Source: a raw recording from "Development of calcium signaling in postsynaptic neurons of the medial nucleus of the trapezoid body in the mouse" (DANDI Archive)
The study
MNTB neurons are glycinergic relay cells in the auditory brainstem, each driven by a giant glutamatergic synapse, the calyx of Held. The authors imaged calcium in brainstem slices from mice aged one day to three weeks, spanning hearing onset (about day 12), while giving transmitter receptor agonists or trains of electrical stimuli.

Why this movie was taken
It is one of many recordings made to compare calcium signalling across ages; it was not chosen for what it shows and may be uneventful. Slice from a female mouse, postnatal day 7, stimulated at 100 Hz; stimulus times are not stored. Widefield GCaMP fluorescence, brighter when calcium rises. Left: fluorescence, fixed contrast, bleaching uncorrected. Right: dF/F against each pixel's running 40 s median, detrended and smoothed (black -8.4%, dark grey none, white +25.3%); sustained changes can be hidden. Paired light and dark edges suggest movement; bands or uniform shifts may be optical. Motion uncorrected. Every second frame of raw frames 31-223 of 240, about 2 s apart, 0-192.2 s; pixels binned 4x4. Scale not recorded; the picture may be rotated or mirrored.

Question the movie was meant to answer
Does calcium in MNTB neurons at this age change during 100 Hz stimulation, and if so in which cells, when and for how long?

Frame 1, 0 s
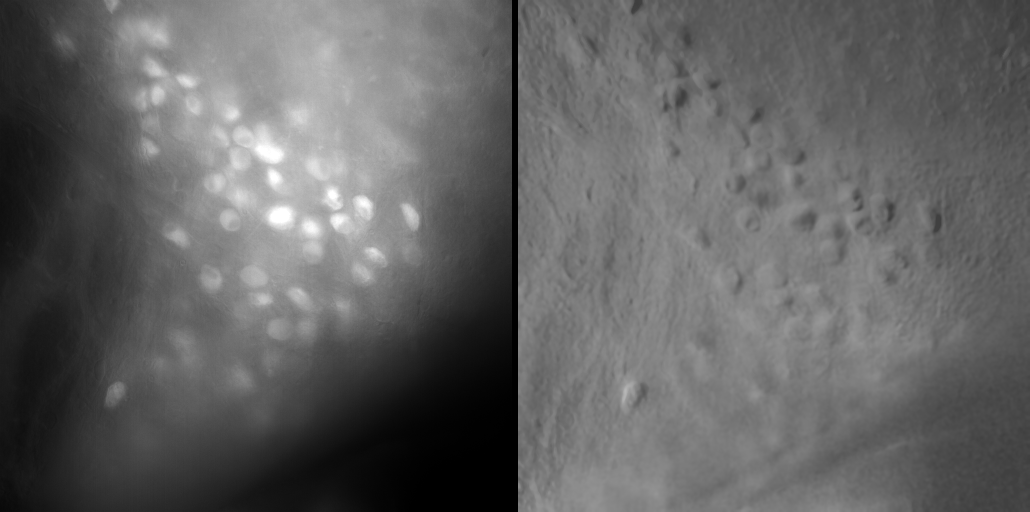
The medial nucleus of the trapezoid body appears here as a band of several dozen round to oval somata, most of them probably principal neurons that express GCaMP. At postnatal day 7, before hearing onset, other work shows that one input, the growing calyx of Held, already dominates most of these cells [PMC7689866]. Glutamate released by the calyx opens AMPA and NMDA receptors. Calcium then enters through NMDA receptors and through voltage-gated channels opened by depolarization and spiking, and pumps, exchangers and mitochondria clear it. A 100 Hz train should make calcium accumulate if the stimulated axons still reach their targets and release keeps pace, although immature calyces depress more than mature ones during trains [PMC12559987].

No cell shows a convincing calcium rise of its own. Its neurons differ widely in resting GCaMP brightness, but that could reflect expression, depth or health as much as calcium. Several somata have a dimmer centre, consistent with indicator kept out of the nucleus. In dF/F the whole field, fibre-rich tissue included, sits about 7% above its running baseline, so this lift does not single out neurons. Many somata look dark only against that raised surround, or have paired light and dark edges, including the isolated cell outside the main cluster. Those edges suggest a small tissue shift, so that cell's bright rim is not evidence of firing.

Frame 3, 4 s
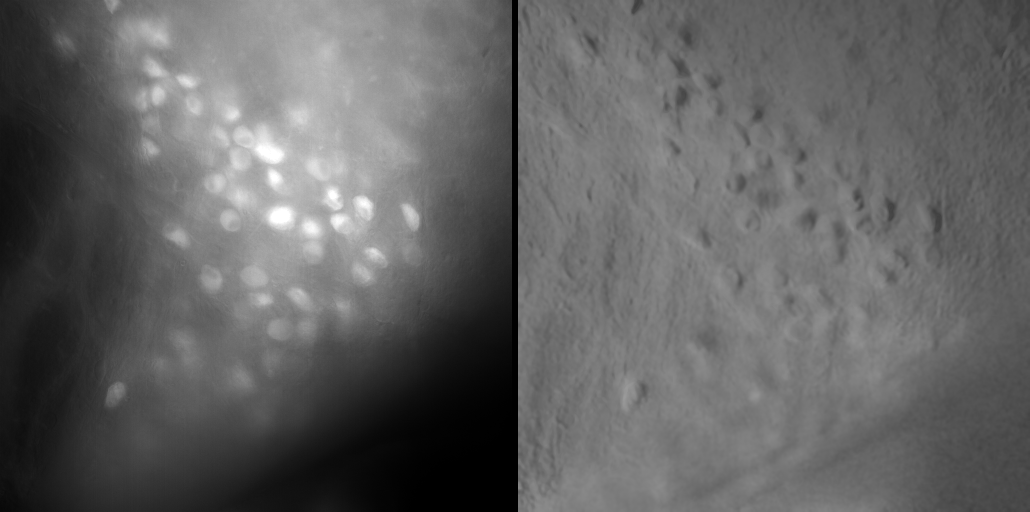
The MNTB neurons show no new response over these 4 s, and no soma brightens by itself in a way that suggests calcium entry. The same cells keep their resting GCaMP brightness. The whole field stays about 7% above its running baseline, which could mask a small calcium change. Within it, the small dark patches and crescents deepen slightly in some somata and fade in others, but they stay mostly along cell edges, as slow tissue drift would produce. A real fall in calcium would more likely dim whole somata, although a small one cannot be excluded beneath this movement.

A 100 Hz train starting now and making the neurons fire repeatedly should load them with calcium, and GCaMP's slow decay would probably keep that visible across frames 2 s apart. The absence of any new rise suggests that either no train is reaching these cells or any response is too small to detect. Isolated spikes, including spontaneous ones, could still go unseen, so quiet calcium does not prove electrical silence.

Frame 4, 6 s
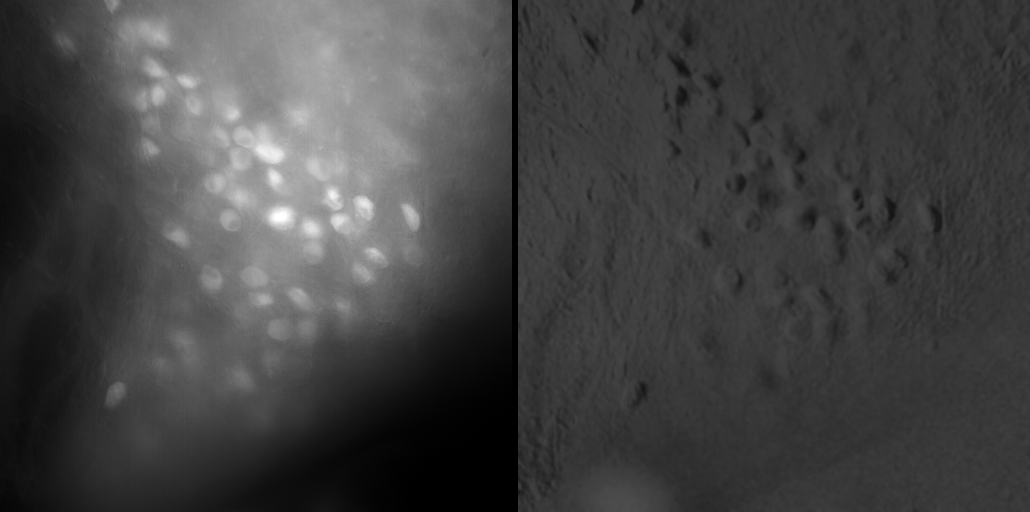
The MNTB neurons still show no convincing calcium response. In dF/F the whole field falls within 2 s from about 7% above its running baseline to just below it, and tissue without visible somata, including the fibre-rich side, falls along with the cells. Clearance of calcium after firing should instead be strongest in responding somata, differ between neighbours and tail off over several frames, so a change in illumination or other optical shift is more likely. Scattered neuropil fluorescence cannot be wholly excluded.

The same somata keep their dark crescents, in keeping with slight displacement. The isolated cell loses its light rim but keeps a dark one, again an edge effect. A small light spot beside a blurred, probably deeper soma low in the nucleus also disappears, too briefly and ambiguously to call a transient. The diffuse glow at the lower border lies outside the nucleus and outlines no cell.

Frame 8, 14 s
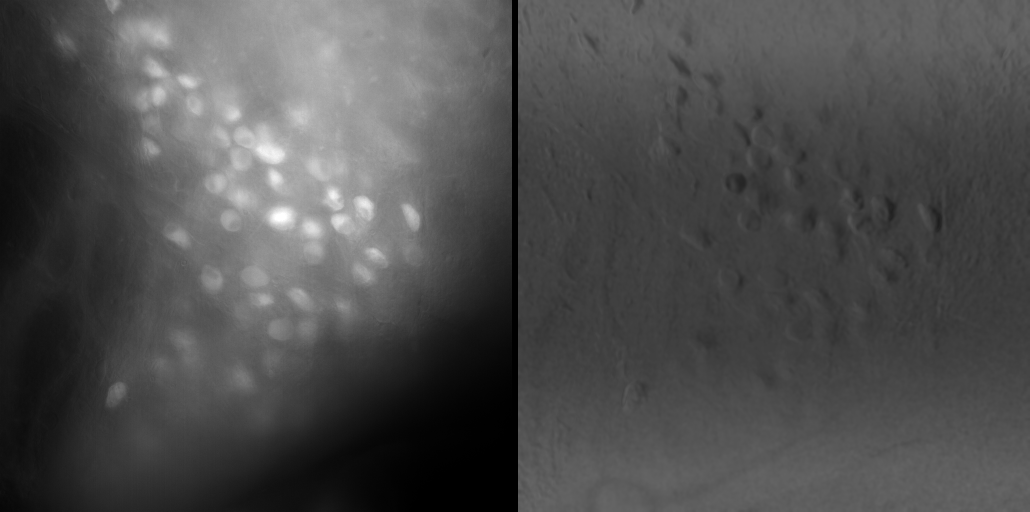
The MNTB neurons remain near rest for another 8 s, with no soma showing the whole-cell calcium rise that a 100 Hz train should produce if it drove repeated firing. At 8 s, and more strongly at 14 s, broad bands of raised dF/F cross the field. They ignore the borders of the nucleus and include the nearly cell-free tissue below it, so uneven illumination or readout explains them better than a wave of synaptic activity.

The dark crescents on many somata fade by 14 s, while the isolated cell regains a thin light rim opposite its dark one. Cells slipping back toward their median position would do this without any change in calcium. One soma at the near edge of the main cluster stays dark across most of its body. It might be slowly lowering its calcium after earlier activity, but a slight focus shift or displacement is as likely, and no preceding rise was seen.

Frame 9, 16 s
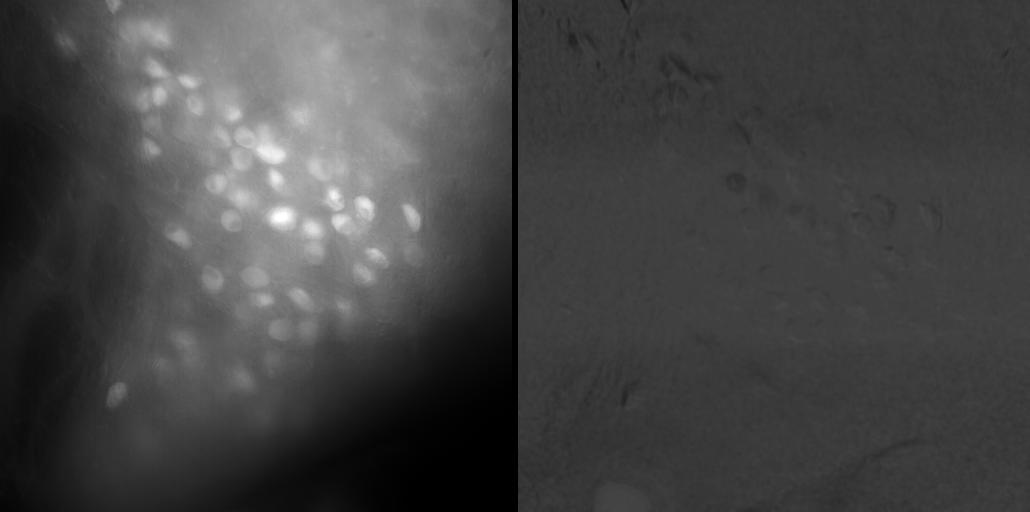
The MNTB neurons stay near rest, and none shows the rise across its whole soma that sustained calyx-driven firing would be expected to produce. The raised dF/F bands disappear within 2 s, and the field settles close to its running baseline. Cells and nearly cell-free tissue change together, so this return supports the optical explanation over calcium clearance after firing.

Paired edges weaken on many somata in the middle of the nucleus, while dark streaks strengthen around the upper cells and the isolated cell keeps mainly its dark rim. Such uneven changes fit a slice shifting or deforming slightly, rather than neurons lowering calcium together. The soma that was dark across its body at 14 s is still dark but now stands out less. Its contrast fades along with its neighbours' edges, which favours displacement or focus over a continuing fall in calcium, though a small recovery of calcium cannot be excluded.

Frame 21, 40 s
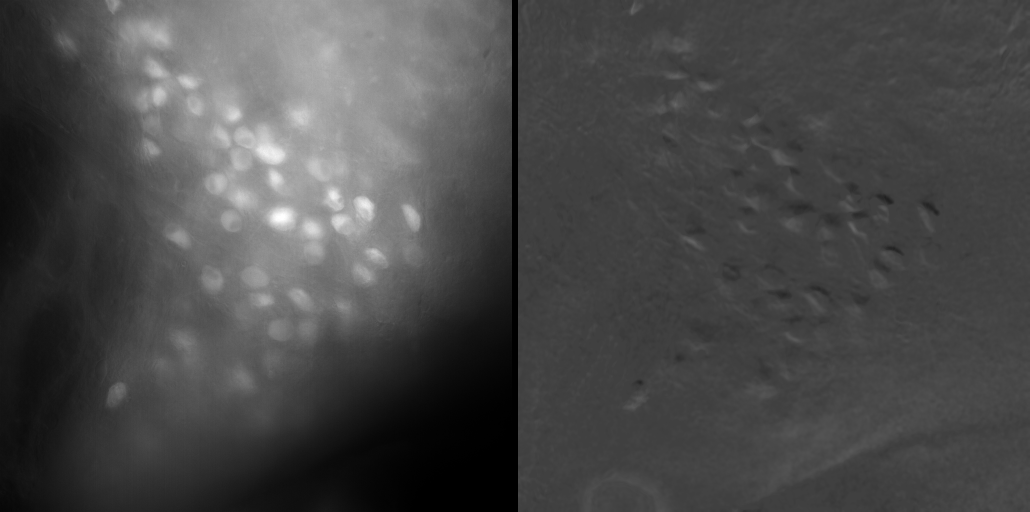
The MNTB neurons pass another 24 s without a sustained calcium rise in any soma, so there is still no sign of a 100 Hz train loading them with calcium. Instead, the tissue appears to move. Paired edges sharpen around 24 s, weaken by 32 s, and return strongly at 40 s in a new orientation. Most somata now have a dark rim on one side and a light rim on the side facing the sparsely populated lower tissue. The isolated cell shows the same pairing, as expected if the slice slid that way, perhaps with perfusion or slow relaxation. Calcium entry should brighten whole somata.

The soma that was dark at 16 s loses its uniform dimness by 24 s, as its neighbours' edges change, which again favours displacement or focus. Around 32 s, darkening at opposite margins of the field crosses cells and cell-free tissue alike, so it is probably optical. Small or brief calcium responses could still be hidden beneath this motion.

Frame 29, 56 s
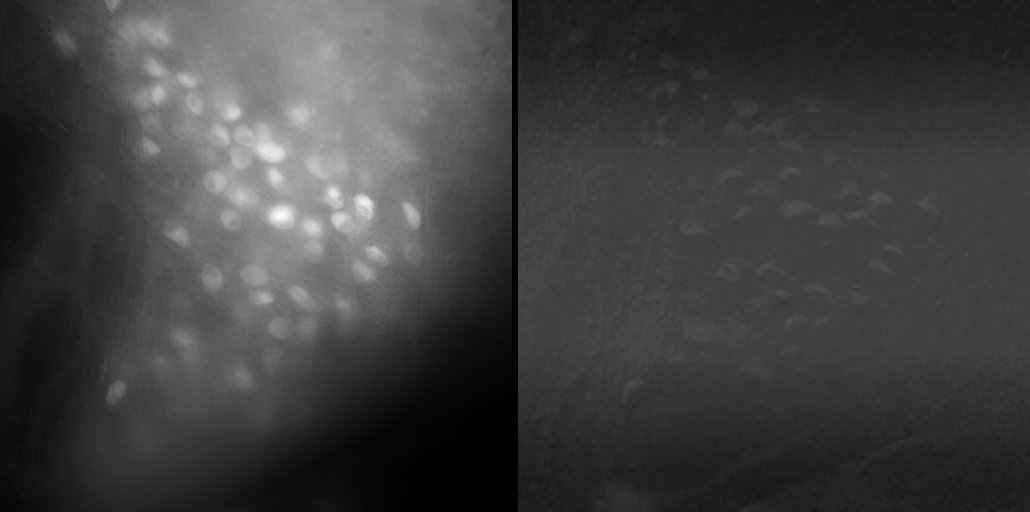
The MNTB neurons still show no clear calcium response to a 100 Hz train, although this interval is less clear-cut than earlier ones. Their paired edges fade by 48-50 s as the slice drifts back. By 54 s many somata instead carry light crescents on the side away from the sparsely populated tissue, where the dark rims lay at 40 s. The somata themselves have shifted slightly that way, and the isolated cell does the same, so reversed movement explains most of this.

A few somata, including a bright central one and a blurred one low in the nucleus, lighten over more of their bodies, and dark partner edges are weak. Slight refocusing could do this, but a small calcium rise shared by several cells cannot be excluded. At 56 s the crescents persist with little growth, whereas continuing calcium entry might have filled whole somata. The simultaneous dark bands cross cells and cell-free tissue alike, so they are probably optical.

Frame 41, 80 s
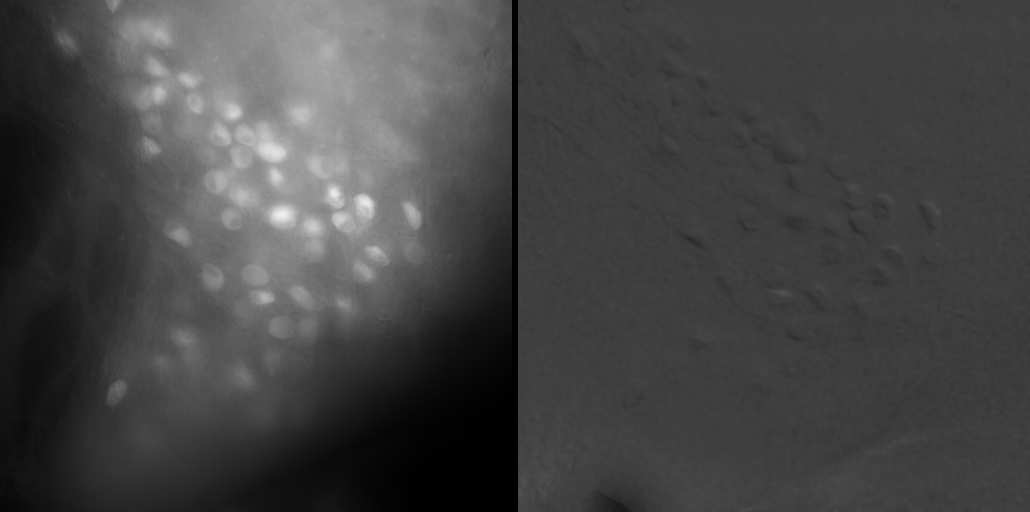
The MNTB neurons finish another 24 s without a sustained calcium rise, and their earlier crescents now look still more like movement. The light crescents persist at 60 s, after the dark bands have gone, and are lost by 64 s. GCaMP could decay over those few seconds after a brief burst of firing, so timing alone does not rule out a small shared response. However, the fibre-like texture beside the nucleus and the isolated cell fade along with the crescents, which favours the slice sliding or refocusing.

The nucleus is almost flat at 70-72 s. Paired edges then build from 74 s, are strongest near 78 s and weaken at 80 s, as the slice slides steadily away from the sparsely populated tissue and starts back. Most somata darken along one side or over part of the body. One low in the nucleus carries a light streak, but a dark edge adjoins it, so calcium entry is an unlikely cause. A 100 Hz train that loaded these cells should have brightened whole somata; either none has reached them yet, or the response is too small to separate from this motion.

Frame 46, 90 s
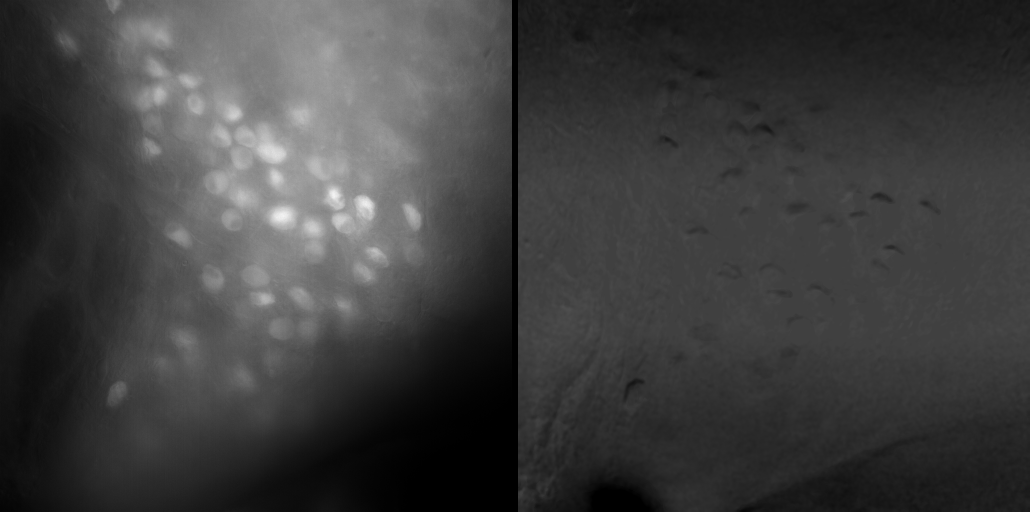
The MNTB neurons still show no calcium rise that would mark a 100 Hz train driving them. The edges seen at 80 s fade by 82 s, and the light streak on the low soma is gone by 84 s without spreading through its body, which weakens any reading of it as calcium entry.

From 84 s the somata gain dark crescents on the side away from the sparsely populated tissue, which deepen until about 88 s and then hold. The isolated cell shows this most clearly, with a faint light rim opposite, and fibre-like texture beside it sharpens at the same time. The slice is therefore probably sliding back in the direction seen at 40 s. A few blurred, probably deeper somata dim more broadly; refocusing is likelier than falling calcium, since no rise came first. A dark patch at the lower border, outside the nucleus, deepens through this interval and outlines no cell; something may be moving there. At 90 s darkening at opposite margins of the field crosses cells and cell-free tissue alike, again probably optical.

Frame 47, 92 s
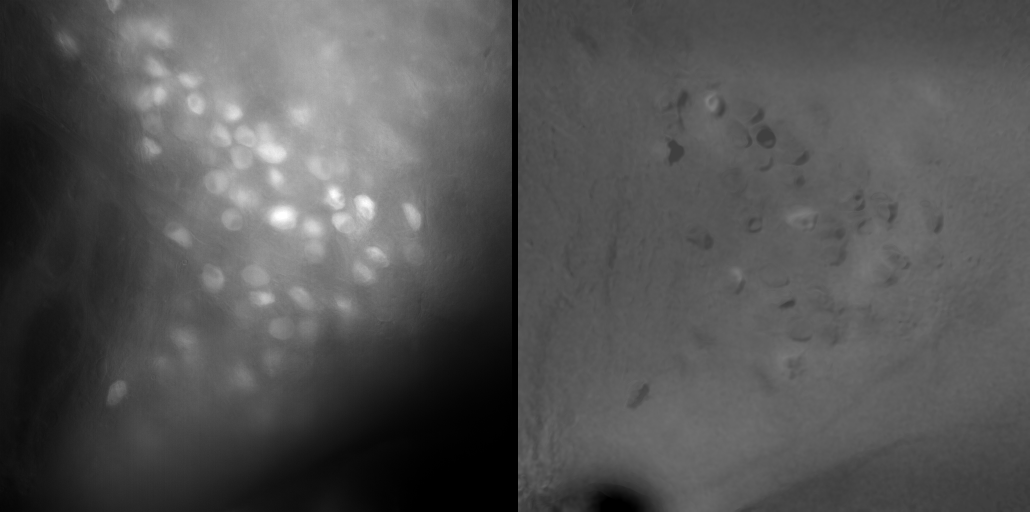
Calcium now probably rises across the nucleus within a single 2 s step, as expected when a stimulus train drives many afferents together. Somata and the tissue between them brighten about 6% above their level just before, while the fibre-rich side gains much less. Most somata rise no more than their surround, so out-of-focus neurons, dendrites and perhaps axons supply much of the light. The bright central soma and one upper soma rise several percent further, and a few others begin to.

Stimulus times are not stored, but in four other recordings from this dataset, three at postnatal day 7 and one at day 14, fluorescence also rises sharply at about 90-94 s. A 100 Hz train starting around 90-92 s is therefore the likeliest cause. Glutamate released by calyces could depolarize the neurons and admit calcium through NMDA receptors and voltage-gated channels, although direct excitation by the electrode would look the same.

The slice shifts slightly and edges change on many cells, but by less than at quieter moments. Several somata, including the isolated one, look dark only against the raised surround. An optical share of the rise cannot be excluded.

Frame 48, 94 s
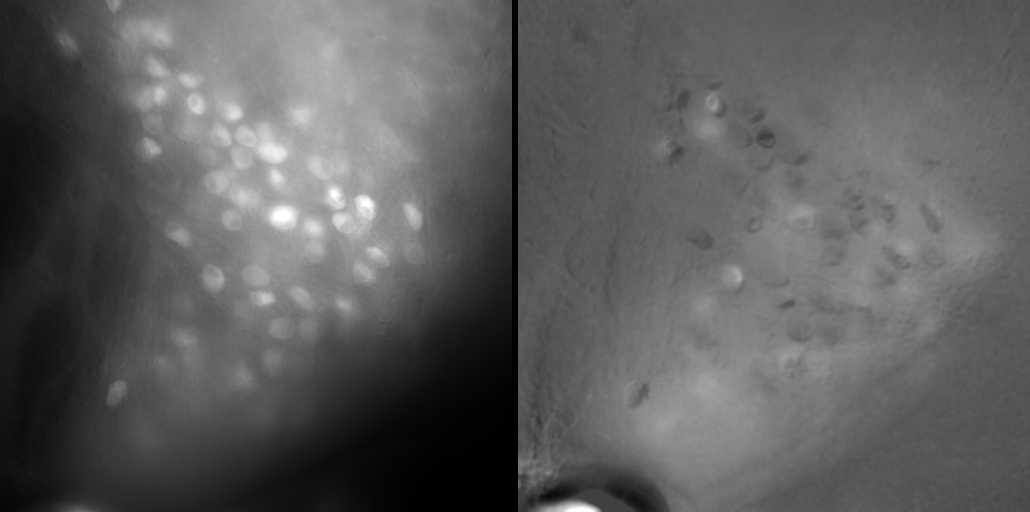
The calcium rise strengthens throughout the nucleus, so entry is still outpacing clearance. Somata and surrounding tissue now stand about 9% above their level before 92 s. The increase is largest around the lower somata and the tissue just below them and reaches the far side of the cluster, while the fibre-rich side gains only about 3%. A field-wide lamp change should not be so uneven, which favours active neurons and neuropil, much of it out of focus.

Against this shared rise, about ten somata brighten further. Two upper somata and a blurred, probably deeper one low in the nucleus rise 7-10% beyond their surround. One lower soma fills across nearly its whole body, gaining about 15% in all. Such unevenness could reflect which axons the train recruited, how well release holds up, or how much each cell lies in focus.

The isolated cell also brightens, by about 10%, although its edges make it look dark against its surroundings. The slice hardly moves in this step. A bright body now enters at the lower border; its glow may add to nearby tissue, but the rise began before it appeared.

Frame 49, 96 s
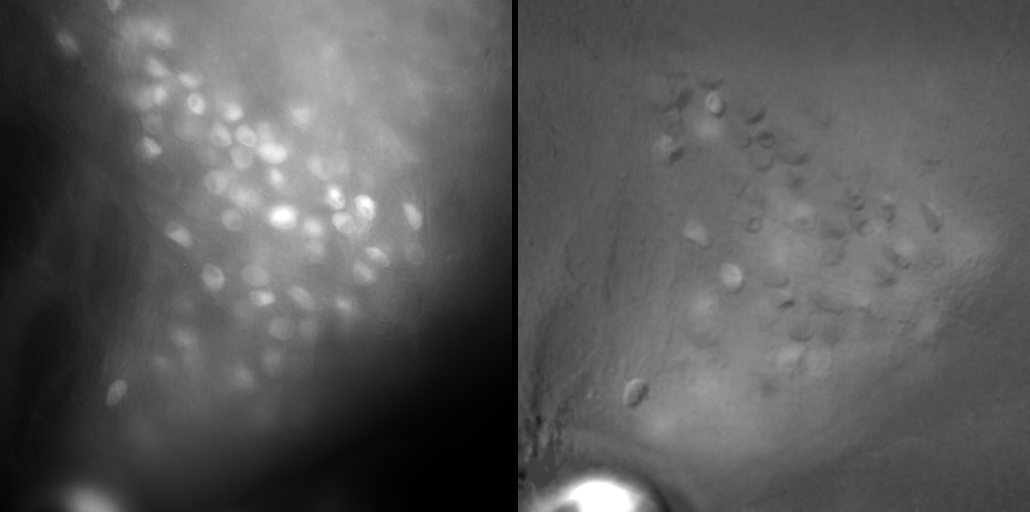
Calcium holds near its peak across the nucleus, so entry and clearance are now nearly balanced. Somata and surrounding tissue stay about 8-9% above their level before 92 s, only just below 94 s. This plateau fits a train still running or just ended, since GCaMP decays slowly, but the stimulus's end is not recorded.

Recruitment is not quite simultaneous. The soma at the fibre-rich edge had risen only with its surroundings until 94 s, and now gains nearly 7% beyond them, with light across most of its body. The lower soma, two upper somata and a blurred, deeper one also reach their highest contrast, and about a dozen somata now stand at least 3% above their surround. Another upper soma, which lagged its neighbours at 92-94 s, begins to rise. These delays could reflect weaker inputs, different axons or local release from stores.

The bright body at the lower border is larger and nearby fibre texture is distorted, so something may be pressing on the slice there. Overall displacement is nevertheless small, and it would not lift the whole nucleus together. Edges on individual cells, including the isolated one, still owe something to movement.

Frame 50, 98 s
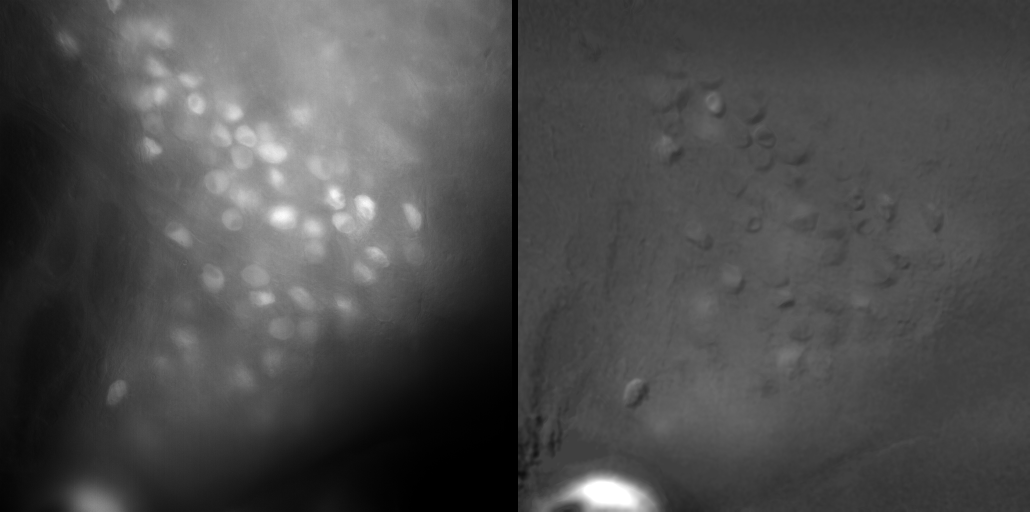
Calcium falls across the nucleus as clearance overtakes entry, probably because the train has stopped. Somata and surrounding tissue drop from about 8-9% to about 3% above their earlier level within 2 s. The fall is largest where the rise was, as removal by pumps, exchangers and mitochondria would predict, although changing illumination may contribute and GCaMP's own decay limits how fast it can appear.

Individual neurons recover differently. The soma at the fibre-rich edge loses most of its brief excess, and the lower soma more than half of its own. Two upper somata and a blurred, probably deeper one low in the nucleus keep almost all of theirs, about 8-10% above their surround. They may have taken on more calcium, clear it more slowly, or remain active after the train. Another upper soma is still rising slowly, which simple clearance would not do.

Edges on many cells, including the isolated one, barely change, and the bright body at the lower border stays in place. The slice therefore did not simply slide back, which strengthens the case that this was a real calcium response.

